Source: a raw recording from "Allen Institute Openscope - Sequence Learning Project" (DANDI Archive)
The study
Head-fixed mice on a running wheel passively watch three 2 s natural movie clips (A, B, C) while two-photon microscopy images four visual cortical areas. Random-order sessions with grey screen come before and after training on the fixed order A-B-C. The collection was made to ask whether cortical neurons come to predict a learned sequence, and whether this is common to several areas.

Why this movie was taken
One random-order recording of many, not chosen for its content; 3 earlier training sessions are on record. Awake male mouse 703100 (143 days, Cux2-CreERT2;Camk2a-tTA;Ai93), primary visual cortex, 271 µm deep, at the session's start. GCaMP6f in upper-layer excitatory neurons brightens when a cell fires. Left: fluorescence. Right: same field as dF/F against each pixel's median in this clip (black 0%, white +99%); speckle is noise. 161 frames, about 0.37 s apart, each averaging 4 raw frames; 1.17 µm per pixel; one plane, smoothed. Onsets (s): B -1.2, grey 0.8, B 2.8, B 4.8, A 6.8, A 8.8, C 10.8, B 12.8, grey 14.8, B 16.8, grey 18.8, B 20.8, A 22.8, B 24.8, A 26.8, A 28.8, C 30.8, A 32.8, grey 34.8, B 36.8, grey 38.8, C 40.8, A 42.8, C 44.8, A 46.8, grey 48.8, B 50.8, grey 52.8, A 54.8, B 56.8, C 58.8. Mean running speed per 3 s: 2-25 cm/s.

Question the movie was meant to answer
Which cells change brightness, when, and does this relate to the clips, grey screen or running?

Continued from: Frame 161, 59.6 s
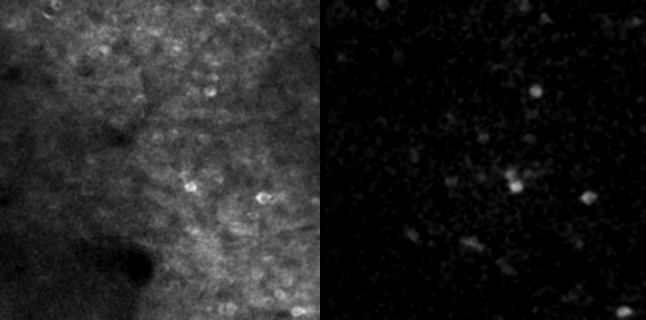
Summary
Upper-layer excitatory neurons in visual cortex fire sparsely, and the active group changes within about a second. Visual drive, recurrent input, inhibition and behavioural state probably select them together; GCaMP6f reports their firing with a lag.

Each clip draws its own timed set. In C a right-hand soma lights about 0.4-0.5 s in (11.2, 31.3, 41.3, 59.2 s, but not at 45.3 s), an upper-field soma follows in all five Cs, upper-left cells join but change from one C to the next, and lower-right cells and a neuropil rise end the clip. Late in A one upper-right soma fires in eight of nine presentations, with several right-hand and lower-right cells; a triangular cell joins in four (8.6, 10.4, 24.6, 44.7 s). About 1 s into B a top-edge soma lights in eight of ten presentations, failing at 57.7 s.

In all seven greys the neuropil falls to about 4-6% below its median, while a few cells fire through grey or just after the clip stops (35.7, 49.5, 53.2 s).

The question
The movie largely answers it for the clips. The same somata return at the same phase of A, B or C, and roughly a quarter to a third of 128 active somata repeat more alike within a clip than shuffled clip labels predict. The upper-right late-A cell is never active late in B, C or grey. Timing holds better than strength or membership, in line with mouse V1 responses to natural movies, which come in episodes stable in time but variable in gain across weeks (PMC8397750). Many cells are not exclusive: a mid-field soma lit in C at 59.6 s is also lit in A at 9.7 s. Grey lowers activity overall. A loss-of-movie response is suggestive in one mid-field cell, mainly after A; a right-edge cell active in three greys also fires in most Bs. Running in 3 s means does not track overall activity positively: the neuropil swings with grey at a steady 23-25 cm/s (15-21 s), and few cells fire late in the clip at about 20 cm/s. Faster changes in speed, and arousal, cannot be judged. Sequence prediction is not shown: the C cells are silent as C begins after A and B.

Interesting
1. Strong somatic events sometimes light thin processes that fade before the soma (8.6-8.9, 41.7-42.4 s). These are probably dendrites invaded by back-propagating spikes and clearing calcium faster. I am fairly sure they belong to the cells, less sure of the mechanism, because one plane cannot trace them and dim signals reach the noise sooner. Fast volumetric imaging with somatic voltage recording could test it.

2. Neighbours can alternate (lower-edge pair by 7.1 s; upper-right pair at 12.3-12.7 s), yet adjacent lower-right pairs fire together late in C. The pair differs between Cs (42.8 and 46.5 s), and upper-left cells about 50 µm apart replace each other at one phase of C (11.5, 41.7, 45.8 s). This could reflect local groups sharing drive, with varying gain deciding who responds. Confidence is moderate for the timing and low for connectivity. Many repeats, then paired recording or single-cell optogenetic stimulation, could test it.

3. Early A drives fewer cells later on (43.9, 47.7, 55.8 s) than around 7-10 s, while late-A cells keep responding (44.7, 48.8, 56.6 s). Adaptation specific to some cells or a change in internal state could explain it; slower running does not, since the mouse runs faster later, and the tissue shows no obvious drift. Confidence is low. Tracking the same cells over many As, with pupil and running, could separate these.

